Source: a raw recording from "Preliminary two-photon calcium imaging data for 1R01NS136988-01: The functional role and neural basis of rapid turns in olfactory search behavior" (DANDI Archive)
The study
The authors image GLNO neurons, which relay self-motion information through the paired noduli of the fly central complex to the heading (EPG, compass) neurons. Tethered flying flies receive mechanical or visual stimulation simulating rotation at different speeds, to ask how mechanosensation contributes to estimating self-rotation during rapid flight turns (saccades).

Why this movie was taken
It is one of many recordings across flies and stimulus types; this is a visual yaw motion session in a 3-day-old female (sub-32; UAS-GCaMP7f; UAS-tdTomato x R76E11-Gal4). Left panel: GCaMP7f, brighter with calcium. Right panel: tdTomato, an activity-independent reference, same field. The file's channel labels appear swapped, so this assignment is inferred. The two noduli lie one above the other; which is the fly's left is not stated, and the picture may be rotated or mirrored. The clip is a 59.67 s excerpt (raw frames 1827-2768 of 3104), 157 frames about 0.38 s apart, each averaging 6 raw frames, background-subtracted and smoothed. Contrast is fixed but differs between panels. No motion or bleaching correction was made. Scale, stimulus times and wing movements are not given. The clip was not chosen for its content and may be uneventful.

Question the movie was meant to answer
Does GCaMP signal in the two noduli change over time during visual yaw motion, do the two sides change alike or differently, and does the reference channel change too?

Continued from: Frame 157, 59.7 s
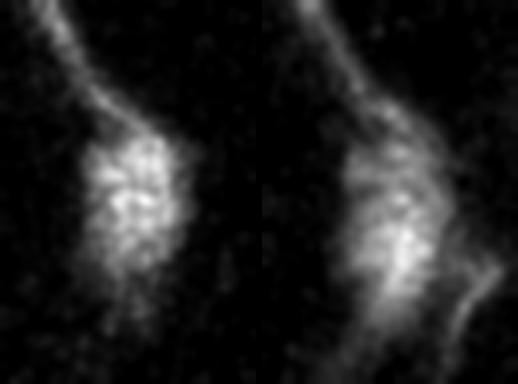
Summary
GLNO neurons relay signals from the gall and lateral accessory lobe to the nodulus of their own side (PMC6283239). Other work places their outputs onto PEN neurons (PMC9477501), which shift the EPG heading bump (PMC5440168), so the difference between sides can encode turn direction. Here the two populations repeatedly traded calcium, mostly in opposition. The upper led at 0.0 s, the lower at 1.1 s, and the upper again by 1.9 s. Both dimmed together near 6.1 s. The lower side led from 13.0 to 14.9 s before the upper reloaded at 15.7 s. Irregular exchanges followed, some stopping near balance, as at 22.6 s, and some giving the lower a lead for a single sample, as at 26.0 s. The upper side held more calcium in about four fifths of frames, but faded by 40.2 s, leaving a clear lower lead, then reloaded by 40.5 s. The lower led again from 51.3 to 52.4 s and the upper at 53.9 s. The upper still led at 59.7 s. Changing visual rotation or steering probably drove these switches, but neither was recorded here.

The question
The movie answers this partly. GCaMP7f clearly changes in both noduli, usually in opposite directions (correlation about -0.65): compare upper dominance at 15.7 s, near balance at 22.6 s and the lower lead at 40.2 s. Shared dips (6.1, 57.4 s) and co-activation (9.2 to 10.7, 34.8 to 35.6, 40.5 to 41.3 s) show that the sides sometimes change alike. tdTomato changes too, by roughly 11% around its mean in the upper nodulus and 7% in the lower, against 27% and 33% for GCaMP7f. It follows each side's calcium without delay (correlations 0.97 and 0.87), in nearly fixed proportion and in the same patches, whatever the local tdTomato brightness. Bleed-through of GCaMP7f into the reference explains this better than movement or focus, and it does not inflate the calcium swings; a few samples, such as 22.6 s, also suggest slight focus loss. Because tdTomato is brighter in the lower nodulus in every frame, that brightness alone is not evidence for a switch. Without stimulus times or wing movements, no change can be assigned to visual yaw. One hint is a weak component near 12 s in the difference between sides; three visual sessions from other flies show it strongly, but this fly's other visual session and a mechanosensory session do not.

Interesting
First, the upper neurons' process also lost GCaMP7f signal as its terminals did at 40.2 s, while staying clear in tdTomato, and the two tracked each other across the clip. Activity probably changes throughout the neuron rather than by gating at terminals alone. Confidence is moderate; imaging the gall and nodulus together, with motion correction, would test this.

Second, shared dips and co-activation held for about 0.8 to 1.5 s suggest a common drive, perhaps flight state or motion strength, added to a turn signal. Confidence is moderate, because indicator decay can mimic brief overlap but not a held plateau. Regressing the sum and difference of the two sides on wingbeat and stimulus velocity, with a no-motion control, would test it.

Third, upper peaks exceeded lower ones although tdTomato was stronger below. This could reflect a turning bias, or merely unequal GCaMP expression or focus. The difference is clear, its cause is not. Mirror-symmetric yaw stimuli, volumetric imaging and each side's own baseline would separate these; a turning bias should track the stimulus or steering.

